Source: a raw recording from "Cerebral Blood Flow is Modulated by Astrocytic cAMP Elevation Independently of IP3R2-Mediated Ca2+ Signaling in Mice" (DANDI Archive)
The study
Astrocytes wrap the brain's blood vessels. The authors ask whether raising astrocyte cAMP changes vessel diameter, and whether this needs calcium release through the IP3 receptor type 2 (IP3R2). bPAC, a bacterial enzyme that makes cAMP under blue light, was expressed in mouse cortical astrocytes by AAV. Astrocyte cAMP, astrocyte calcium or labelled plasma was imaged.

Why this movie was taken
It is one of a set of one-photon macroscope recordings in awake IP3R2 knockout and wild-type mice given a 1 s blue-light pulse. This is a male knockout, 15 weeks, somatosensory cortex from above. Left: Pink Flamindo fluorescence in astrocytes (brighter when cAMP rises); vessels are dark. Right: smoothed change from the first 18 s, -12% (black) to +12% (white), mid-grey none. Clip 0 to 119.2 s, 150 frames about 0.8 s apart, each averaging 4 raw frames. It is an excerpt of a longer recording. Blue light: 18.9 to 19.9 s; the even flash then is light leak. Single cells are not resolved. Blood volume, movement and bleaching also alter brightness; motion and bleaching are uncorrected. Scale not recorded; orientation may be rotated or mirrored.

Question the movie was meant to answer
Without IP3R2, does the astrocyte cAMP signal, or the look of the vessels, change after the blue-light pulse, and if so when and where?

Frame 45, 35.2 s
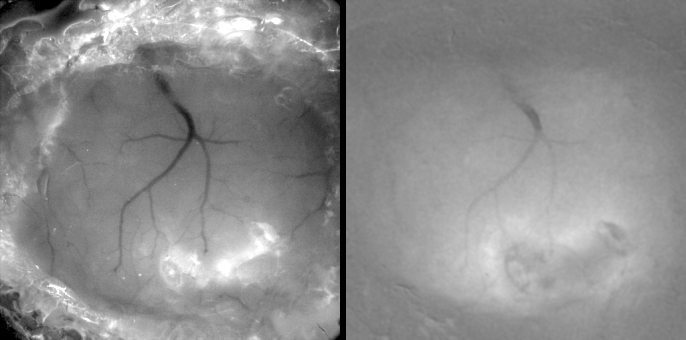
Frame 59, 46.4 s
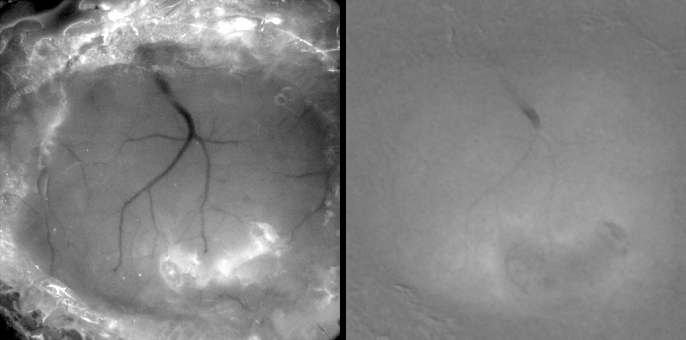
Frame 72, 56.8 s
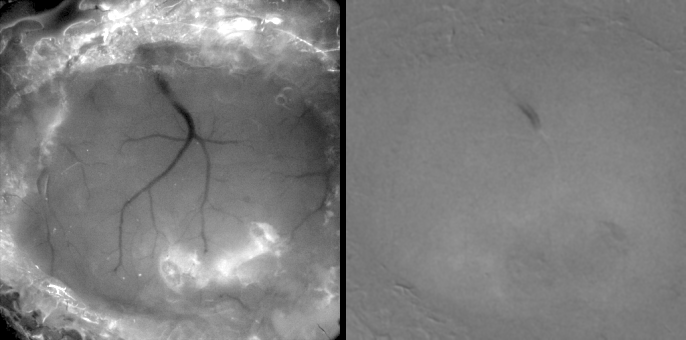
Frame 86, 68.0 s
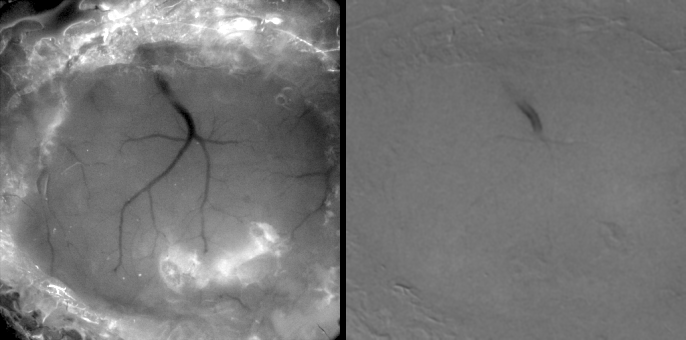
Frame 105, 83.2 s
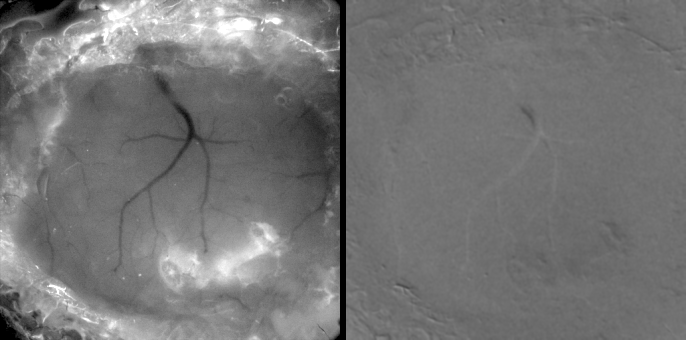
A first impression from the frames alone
One trunk segment stays wide and blood-filled for tens of seconds while its own branches swing the opposite way. Seen: a short trunk segment ending sharply at the fork darkens from about 30 s and stays dark past 80 s. Notes give a width up to about 20 to 25% above the pre-pulse value at 68 s. At 44.0, 64.0, 71.2 and 83.2 s the branches are paler than baseline while this segment is still dark, so the tree does not act as one unit. Before the pulse (0 to 18.4 s) trunk and branches changed sign together. Inference: two vascular processes overlap, a fast tree-wide swing and a slow segment-specific dilation or filling. The split appears only after the pulse, but it was not present immediately, and a second widening near 113 s shows the trunk can widen without light. A compliant vein segment, a locally relaxed artery, or drowsiness could all fit.

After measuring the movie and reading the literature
One stretch of brain vessel widens alone
In both recordings of one awake mouse, the same short piece of a large brain-surface vessel, probably a vein, became about 10 to 20 per cent wider for roughly half a minute to a minute while the vessels joining it hardly changed width; the cause was not tested, and no clear match was seen in single recordings of four other mice.

What could not be tested comes first. There were no recordings without light, no behaviour trace and no plasma imaging. Cause, light dependence and vessel type are therefore open, and the finding rests on one mouse.

What is seen. In 2 of 2 recordings of this knockout mouse, the same short trunk segment beside the main fork widens for tens of seconds. In the main movie its upper part is 11% wider at 30-36 s and 22% wider at 64-72 s, against a baseline of 5.8 px; the lower part gains 4-14%. The change fills about 36 px, from a fixed step in appearance to the fork, and fades at the fork. At its centre both edges move outward by about 0.7 px while the field drifts 0.2-0.3 px. In the second recording the gain is 9-16% at about 41-69 s. Branch widths stay within about 5% in window means. Frame averaging and resizing cannot produce this. Excerpting limits the baseline to 18 s.

What is not seen. The branches do not swing the opposite way. Fast swings are shared (r 0.85 and 0.89). The trunk carries an extra slow offset, so it stays dark when everything dips. The reader's idea of two overlapping processes is supported for this segment.

What speaks against it. The segment already varied by about 10% before the pulse. In the replicate the slow trunk and branch signals still correlate at 0.51, and edge movement is uneven near the fork. No clear match was found in four other mice, but one has clipped vessels with a late, unmeasured trunk darkening, and coverage of the widest trunks was partial. One spot in another mouse darkens as strongly without widening; I attribute it to movement without proof.

Cause, by inference. A draining-vein segment changing tone or wall pressure is the best reading, about 60%. An artery or a side arteriole remains possible, about 20%. A light or cAMP trigger is about 10%: widening follows the pulse in both recordings, but with different delays, and it returns at 110 s without light. A link to movement is only suggestive, with weak correlations of mixed sign and a counterexample at 66 s.

Literature. The source paper was not accessible. The nearest paper opened, PMC11931294, shows large draining veins constricting at locomotion separately from cortical vessels. What is left as new is small: a lasting widening that ends at a fork. Plasma imaging, sham light and movement tracking would decide it.

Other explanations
1. Light or astrocyte cAMP drives it (about 10%). For: the long widening starts after the pulse in 2 of 2 recordings. Against: onset differs (32 against 41 s), the peak at 68 s comes when the cAMP brightening looks largely gone (judged by eye), it returns at 110 s without light, branches inside the bright zone are spared, and 0 of 4 other pulsed mice show a clear match. The needed test, sham light, was not available.
2. Artery, or an arteriole beside a vein (about 20%). For: pial arteries dilate about 20% in running mice (PMC4181491); a thin vessel is visible beside the trunk; edge movement is uneven in the replicate. Against: near-symmetric edges in the main movie and an abrupt stop at the fork.
3. Movement or focus (about 5%). Against: small monotonic drift, edges moving apart, neighbours unaffected, reversal.
4. Changing background brightness or bleaching (about 2%). Against: log-ratio profiles; recovery and recurrence.
5. Drowsiness: sleep raises cortical blood volume and arteriole diameter (PMC7758068, abstract only). It could be a trigger, but alone does not explain one segment. Untested.
PROCESSING: averaging 4 raw frames, resizing and display gamma act alike along the vessel and cannot create a change confined to 36 px; the segment was not clipped (at most 0.1% of profile samples at the floor). Excerpting does matter: raw frames 231-830 of 1600 give only 18 s before light, and in both clips the segment starts slightly wide (+3.8%, +3.5%), so earlier unseen widenings are possible and the baseline may be unrepresentative.

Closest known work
NEAREST, PMC11931294 (opened in part): in awake mice the large draining veins near the sagittal sinus lose haemoglobin and, in a representative session, constrict at locomotion, separately from barrel-cortex vessels; it cites sharp constrictions of such veins by others and weak smooth-muscle actin in large venules. Same: a large surface vein acting separately. Differs: seconds-long, locomotion-locked narrowing, not tens of seconds of widening. Left as new: a lasting widening bounded by a fork, in 2 recordings of 1 mouse.
PMC4181491 (opened, abstract): most dural vessels constrict (-11.2%) and pial veins dilate (6.6%) at locomotion. Differs: separate vessels, not adjoining stretches of one.
PMC10487464 (opened in part): related preparation; astrocyte Gq stimulation did not change arteriole diameter.
PMC9191662 (opened in part): passages read show no comparable segmental change.
PMC7758068 (not opened, abstract): sleep raises blood volume and arteriole diameter.
PMC5290324 (not opened, abstract): light alone dilates vessels in naive mice.

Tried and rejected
Registration by region: first attempt failed on a library argument, redone; drift is too small. One-sided displacement: rejected for the main movie, less cleanly for the replicate near the fork. Anti-phase branches: rejected. Width maps of six movies: first threshold covered too few vessels, widened; both find the segment in both recordings of this mouse. Gains above 10% in rec_16130254 and one place in rec_16130271 are mostly on clipped pixels and were discounted, though a few rec_16130254 nodes at 11-13% are unclipped. Right-panel contrast gives -0.3, -0.6 and -1.1% as the strongest darkening in 271, 254 and 297; this map did not cover the blurred trunk of 254. The -2.9% spot in 295 appears as a step by 72 s in a movie with large movements; I read it as movement, which is inference, and its share of nodes below -1.5% (1.0%) equals that of the replicate. Motion analysis: too weak to claim.

